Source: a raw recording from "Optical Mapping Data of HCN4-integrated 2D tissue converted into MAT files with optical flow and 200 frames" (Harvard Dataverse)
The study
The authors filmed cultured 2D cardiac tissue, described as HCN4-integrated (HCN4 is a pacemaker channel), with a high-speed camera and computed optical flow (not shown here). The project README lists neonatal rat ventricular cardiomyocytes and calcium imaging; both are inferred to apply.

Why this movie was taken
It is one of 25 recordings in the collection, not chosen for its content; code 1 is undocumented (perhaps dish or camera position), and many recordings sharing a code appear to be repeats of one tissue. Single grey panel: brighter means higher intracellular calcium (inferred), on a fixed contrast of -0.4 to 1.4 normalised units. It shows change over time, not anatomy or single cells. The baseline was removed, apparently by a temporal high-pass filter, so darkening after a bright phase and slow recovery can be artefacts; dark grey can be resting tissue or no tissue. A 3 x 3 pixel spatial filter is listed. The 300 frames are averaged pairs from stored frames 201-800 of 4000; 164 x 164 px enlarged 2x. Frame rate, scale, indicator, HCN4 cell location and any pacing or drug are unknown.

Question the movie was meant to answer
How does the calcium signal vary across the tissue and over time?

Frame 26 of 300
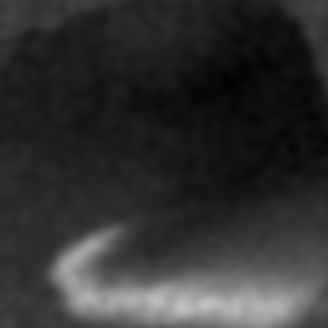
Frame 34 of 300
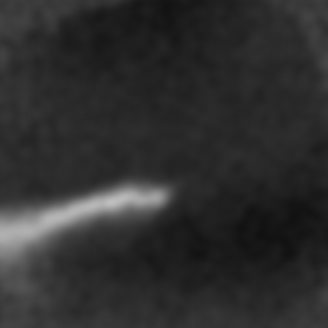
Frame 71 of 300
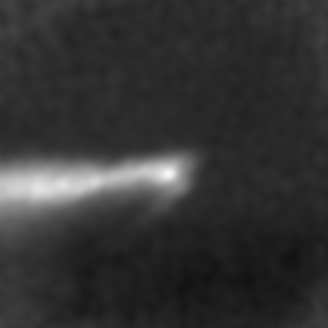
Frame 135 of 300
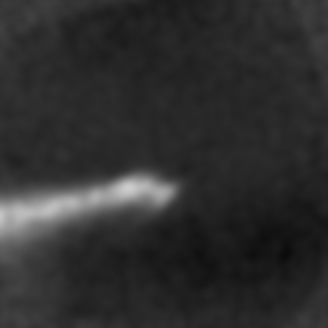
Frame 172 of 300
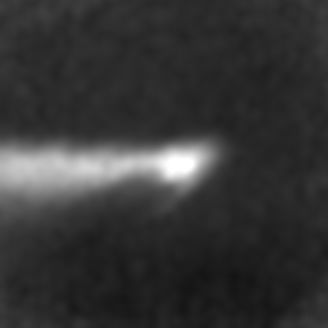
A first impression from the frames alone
The wave tip creeps, then abruptly takes off where the intense calcium patch appears. Seen, ordering frames by phase: the tip moves slowly along the line (frames 129, 163, 197, 231, 265, 1, 35, 103), then travels outward several times faster by eye (frames 71, 171, 172, 206, 240, 274, 9). The intense patch first appears about where creeping ends (frames 71, 137, 171). Known: a small or strongly curved source facing a large resting area conducts with delay, then accelerates once enough current is available. Inference: the tip may be held at a source-sink mismatch like the mouth of an isthmus. The movie does not show whether the strong calcium follows from that release or is merely co-located.

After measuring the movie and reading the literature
Rotating heart wave creeps, turns, then runs fast
In one recording of cultured heart tissue, a wave circling a line of blocked conduction creeps along that line and then, in all eight circuits that could be measured, hands over to a new bend moving about two and a half times faster at the same spot, beside a patch of strong calcium signal; why it does so was not tested.

What sets the two speeds could not be tested: there is no voltage, no reverse rotation and no drug or pacing. What follows is what can be seen.

One wave circles a slanted line of weak signal every 33.2 frames. In 8 of 8 measurable circuits its leading edge creeps at 3.4-3.6 px/frame, then moves at 8.5-8.9, with the break at the same place; two speeds fit better than a smooth curve. The first reader was right about that. The tip itself does not take off: the tracked point jumps 8-11 px from the line to a new bend above it, while the rotation centre stays near the line.

How much is true speed? On the ridge that the bend follows, fronts run at 9.2-9.4 px/frame, against 1.4-1.6 in the creep band. But in one fixed band along the line the true rise is only from 2.7 to 3.9, because the front beyond is oblique. Fixed-line timings show the change in 8 of 8 circuits at three offsets, and extra averaging or blur does not alter it.

The bend's speed is ordinary for its direction: tissue far from the core conducts at 9.5 along a 22-degree axis and 4.5 across it. The creep is slower than either, so a slow strip is also needed. That strip's signal is 0.42 of the patch's, more contrast than modest blur makes. I had also taken a correlation near 0.88 between speed and signal as support. A synthetic movie with uniform amplitude gives 0.92-0.99, so I withdraw it.

The intense patch is real and activates at the break. Elsewhere the full pattern is absent: 0 of 3 other movies. Apparent speed-up at all three offsets occurs at 3 of 6 line ends, and at the two in 1233 it is largely geometry; true speed rises at only one. The patch is therefore a coincidence or a local property in one recording; which cannot be told.

A source-sink hold predicts slower travel where the front is more convex. The correlation is weakly the other way, but this test is weak. My best reading, slow strip plus fast axis, is an inference at about 0.55.

The record reports none of this. The nearest paper opened, on HL1-6 monolayers (PMC6004038), already shows calcium waves circling thin block lines. Only this break and its neighbouring patch are left as new: a new case of a known kind. Filming the reverse rotation, or pacing across the patch while recording voltage, would decide between a fixed tissue property and the turn.

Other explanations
R1. Source-sink hold at the line's end, about 0.25. For: very slow conduction there; convex front in the creep band (0.17/px at smoothing 1.5, 0.09 at 2.5). Against: speed and convexity correlate weakly positively (+0.27 to +0.31), the fast bend is convex (0.118/px), and the lower-half band is nearly flat yet slow. This is a weak test: curvature and speed share one activation map and direction is not controlled.

R2. Tracking and geometry (leading point passes from tip to bend; oblique fronts look fast), about 0.1 as the whole story, but a definite part. For: the jump, only a 1.4-fold true rise in the fixed band, broadside arrivals in 1233. Against: true speed on the bend's ridge is 9.2-9.4 against 1.4-2.7 in the creep bands. The Barkley null showed little speed change by eye but was not matched in core size.

R3. The patch itself, as a property of the tissue (strong calcium, high excitability), drives release, about 0.07. For: co-location and timing. Against: in 1233 one end shows a true rise (5.9 to 9.5) with no pixel in the top 5% of peak; at the lower end of 1217, 21% of the band is in the top 5% yet true speed does not rise (6.4 to 5.2). Neither has the same slow creep, so this is weak.

R4. Refractory tissue across the line holds the front. Not excluded; activation on the two sides is about 10-27 frames apart and refractory period is unknown.

Averaging, excerpting, filtering: pair-averaging and blur do not create the break. Blur can create the speed-peak correlation and lower the signal in slow tissue. Baseline removal could alter amplitudes, not a fixed break point; the excerpt covers 600 of 4000 stored frames.

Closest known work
Nearest opened: PMC6004038, HL1-6 monolayers imaged with Fluo-4 calcium. Same: stable reentry around thin lines of block or slowing; the authors report no increased front curvature near cores. Differs: other cell type, microscopic scale; the passages read give no creep-then-fast break or patch at the line's end. That break and patch in one recording are what is left as new.
PMC5874259 (opened): source-sink mismatch in infarct reentry. Same: fronts slow into a larger load and accelerate when load falls. Differs: infarct geometry, not a monolayer.
PMC11522836 (opened): conduction review. Same: pig longitudinal/transverse ratio 2.4-2.5; slower entrance and exit than isthmus in several human studies. Differs: whole hearts.
PMC8494009 (opened): linear-core rotors as phase-defect lines. Same: front end on a block line, singularity detection unreliable. Differs: no tip-speed break in the passages read.
PMC11481322 (opened): human atria. Same: uneven conduction and pivots at low-voltage zones. Differs: electrograms.
PMC13705599 (opened): phase-defect methods including a simulated linear core. Differs: no speed break in the passages read.
PMC6062105, PMC3817246 (not opened): source-sink and microheterogeneity.

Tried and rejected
Speed-peak correlation as evidence for weak tissue: withdrawn after the uniform-amplitude synthetic gave 0.92-0.99. Repeat in 1217 and 1233 as support: narrowed after per-circuit and true-speed tests. Aliev-Panfilov sheets: rotor left the domain, discarded. Stretched Barkley tracker null: unmatched, weak. Singularity path: unreliable on a block line. Lower-end per-beat tracker fits: unstable, break 14 to 24; the fixed-line test there shows a speed-up only at 5 px, 9 of 9, and 0 of 9 at 8 and 12 px. First script failed on a missing module.

